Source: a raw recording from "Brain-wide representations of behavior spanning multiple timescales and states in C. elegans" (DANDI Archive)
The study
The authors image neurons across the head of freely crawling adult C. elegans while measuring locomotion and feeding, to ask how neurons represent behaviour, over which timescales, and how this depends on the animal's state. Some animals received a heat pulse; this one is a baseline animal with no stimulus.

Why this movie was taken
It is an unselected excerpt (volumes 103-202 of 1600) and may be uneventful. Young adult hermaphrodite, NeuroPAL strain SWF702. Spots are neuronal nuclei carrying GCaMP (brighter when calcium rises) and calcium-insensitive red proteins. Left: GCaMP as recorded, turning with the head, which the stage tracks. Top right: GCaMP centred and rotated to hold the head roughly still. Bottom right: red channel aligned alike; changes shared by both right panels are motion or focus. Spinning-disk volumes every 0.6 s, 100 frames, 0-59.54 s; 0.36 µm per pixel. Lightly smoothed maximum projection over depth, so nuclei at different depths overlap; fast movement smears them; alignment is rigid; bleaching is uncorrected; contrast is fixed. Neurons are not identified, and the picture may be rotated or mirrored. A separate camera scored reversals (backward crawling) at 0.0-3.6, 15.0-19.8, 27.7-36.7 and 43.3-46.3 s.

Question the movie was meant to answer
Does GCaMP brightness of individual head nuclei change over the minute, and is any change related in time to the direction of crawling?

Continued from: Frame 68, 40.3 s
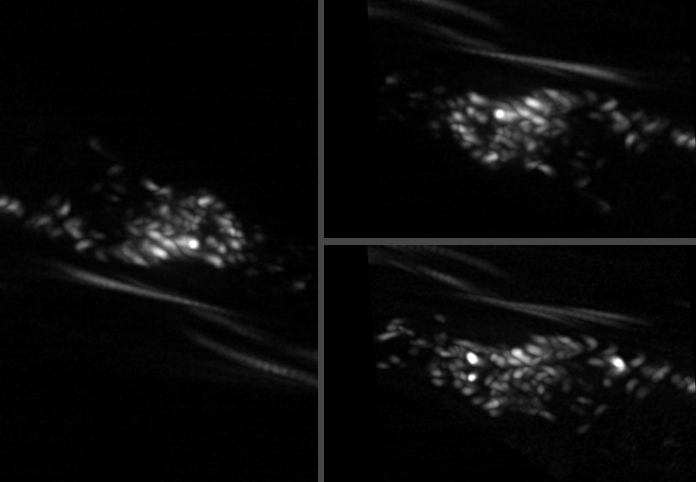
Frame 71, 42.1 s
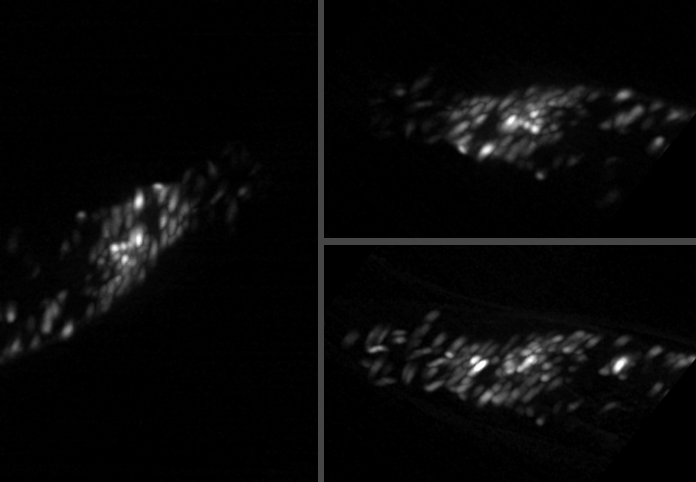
The worm leaves its folded body behind and continues forward, bending its neck away from the trailing row of nuclei. The streaks of its own body are gone by 40.9 s, and by 42.1 s the row lies along the convex side. Muscle opposite the row (dorsal, if the row is ventral) is presumably shortening, as expected in the next phase of undulation.

The far-side neuron near the ring becomes one of the brightest in GCaMP at 41.5-42.1 s, having more than doubled relative to red since the reversal. At about 5 s into the run, this supports a calcium rise like that of the first run, but the bend toward its own side is an alternative driver. Two bright red nuclei also merge into one by 41.5 s, so roll or shifts between depths may still change the apparent ranking.

The row-side neuron at the ring's anterior edge is still fairly bright at 40.9 s and falls to less than half of that by 42.1 s, fitting low calcium once the run is established. The posterior neurons are changing over again: the two adjoining forward-active cells brighten by 41.5 s while the reversal-linked pair starts to fade, so both sets are bright together for a few seconds.

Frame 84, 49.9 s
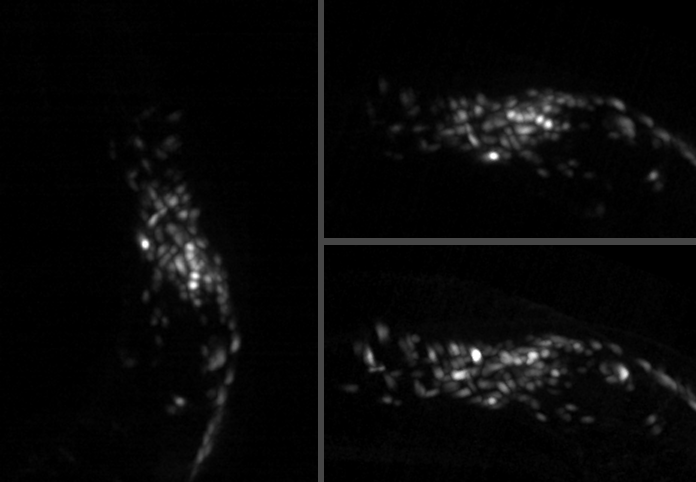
The worm makes a short reversal from 43.3 s, turns, and crawls forward again after 46.3 s. Its head swings roughly 90° toward the trailing row of nuclei between 44.5 and 45.7 s, and smeared nuclei, probably its own ventral cord, appear across from the head on that side. This again suggests an omega-like turn, begun just before the scored end. By 49.9 s the neck curves the opposite way.

The far-side neuron near the ring again follows direction. It stays bright in GCaMP at reversal onset, dims from 44.5 s to about a third of its onset level relative to red by 46.3-46.9 s, is moderate at 47.5 s and fully bright again by 49.3-49.9 s. Because posture is similar and nuclei are sharp at 47.5 and 48.7 s, motion poorly explains this rise. It also precedes the strong bend; RID remains plausible, though RMED is not excluded.

The row-side neuron at the ring's anterior edge peaks again, more than doubling from 43.9 to 46.9 s with steady red and fading by 48.7 s, a weaker version of its peaks around earlier turns. The two adjoining posterior neurons dim during the reversal and recover with the run. The reversal-linked pair shows no sustained new rise in this short reversal and is dimmer afterwards.

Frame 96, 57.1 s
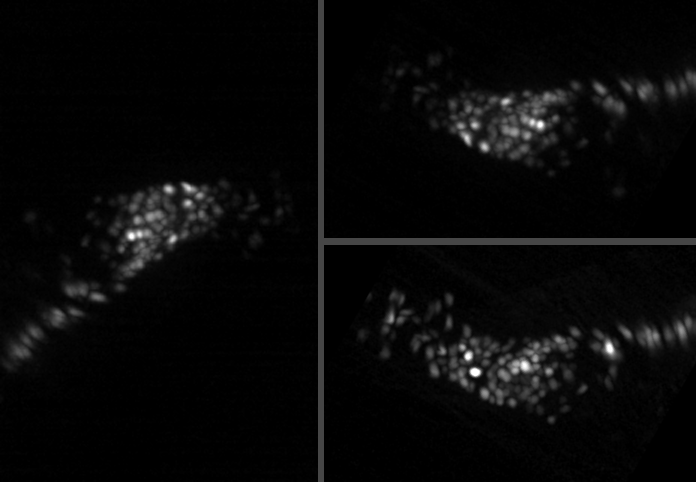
The worm stays in forward crawling, and the far-side neuron near the nerve ring holds its GCaMP signal across opposite bends before weakening. The head swings toward the trailing row from 51.1 to 53.5 s, straightens by 54.7 s, curves away by 55.9 s and is concave on the row's side again at 57.1 s, as expected if muscles on the two sides alternate.

The far-side neuron remains among the brightest through 55.3 s, including bends away from its own side. That weakens the bend-phase explanation and modestly favours a forward-run cell such as RID. By 56.5-57.1 s it is about a third dimmer than at 52.3 s despite similar posture at 57.1 s, sharp nuclei and a nearly unchanged red counterpart. Its calcium has probably fallen with no scored reversal, so direction alone does not set it.

The elongated nucleus just anterior to it now rivals it, perhaps after a small rise. The bright posterior pair here is the two adjoining forward-active neurons, which stay high through most of the run. The reversal-linked pair has faded to about half or less of its brightness in the long reversal, with red still present, while the forward pair has not, so bleaching is an unlikely cause.

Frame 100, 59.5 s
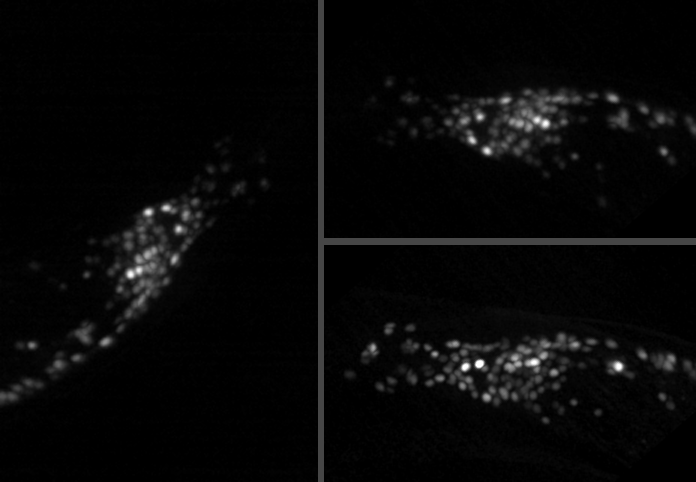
The worm stays in forward crawling and completes another undulation, from a neck concave on the trailing row's side at 57.1 s, nearly straight at 57.7 s, to convex there by 58.9-59.5 s. Muscle opposite the row is presumably shortening as the row's side relaxes.

The far-side neuron near the ring stays visible beside the elongated nucleus but does not clearly regain its 49.9 s GCaMP brightness, even as the neck bends toward its own side. That argues further against bend phase alone setting its calcium. The neuron overlying the brightest red nucleus becomes more prominent in GCaMP by 58.9-59.5 s; changed overlap could explain this. The two adjoining forward-active neurons remain brightest in the posterior group, and the reversal-linked pair is near its lowest of the minute.

Over the minute, neurons of opposite preference alternate. The neuron just behind the ring and its partner nearer the row were brightest in the long reversals and faded over seconds in forward runs. The adjoining posterior pair and the far-side neuron did the reverse, although the far-side cell's late fall needed no reversal. AVA, AVE or RIM for the first set and RID for the far-side cell remain guesses.

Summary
The worm's head ganglia combine sensory and internal signals to select forward or backward crawling, while motor neurons shorten body-wall muscle alternately on two sides. Calcium entering active neurons brightens nuclear GCaMP with some lag.

Over the minute the worm made four reversals (0-3.6, 15.0-19.8, 27.7-36.7 and 43.3-46.3 s), each followed by forward crawling. Forward bends cycled in roughly 3-5 s. During the second and third reversals bends moved from body to neck, as expected when crawling backward. Each reversal ended in a steep bend toward the trailing row of nuclei, probably the ventral cord. The worm's own body probably came alongside the head at 37.9-40.3 s and 44.5-46.9 s.

Two sets of neurons alternated. The neuron just behind the nerve ring and a partner nearer the row were brightest in reversals; two adjoining posterior neurons and a far-side neuron near the ring were brightest in forward runs. A row-side neuron at the ring's anterior edge brightened during reversals and around the turns ending them.

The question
Yes, for several nuclei, as an association. The reversal-linked pair was at the top of the display range in the first reversal, faded through the first run, partly recovered at 17-19 s, sank by 27-28 s, returned to the top at 32.5-39 s and fell to about half or less by 57 s, with red steady. It did not clearly rise in the short fourth reversal. The fall takes seconds, so the cells look bright in both directions if traces are not followed; AVA calcium is known to decay slowly after reversals (PMC8439659). The adjoining pair did the reverse. The far-side neuron's GCaMP relative to red was two to three times higher in the first, third and fourth runs than in the first three reversals; its second-run rise was weaker, and in the fourth reversal it fell to that low level by the end. It also fell near 13-14 s, before a reversal, and by 57 s without one, so direction alone does not set it. The row-side neuron peaked at 18.6-20.4, 37.9-38.5 and 46.9 s. Four reversals, overlap, clipping of the brightest nuclei and no identities leave this short of proof.

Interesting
First, all four reversals ended with a bend to the same side. This could reflect the ventral bias known for post-reversal turns. The repeat is fairly secure; the side is inferred from the row. Ventral landmarks would settle it, and silencing RIV or SMDV would test the drive.

Second, the far-side neuron kept its signal through opposite bends, then faded within a continuing run (52.3-57.1 s). RID has a dorsal soma, is quiet in reversals and rises in forward crawling (PMC5120884), but its reported peak comes about 10 s after the switch, later than here. The cell could encode run onset, speed or a decaying state. Confidence in the rise is good, in identity low. NeuroPAL identification and comparison with speed across many runs would separate these.

Third, an isolated far-side nucleus behind the ganglia brightened around the end of the first and third reversals, several-fold with red steady (peaks near 5.4 and 39.7 s), and weakly after the other two. With the row-side neuron, it might report the turn or the switch out of reversing rather than direction itself. Confidence is moderate for the change, low for the cause. Aligning traces to reversal start, turn and run onset over many reversals, then inhibiting the identified cells, would test this.

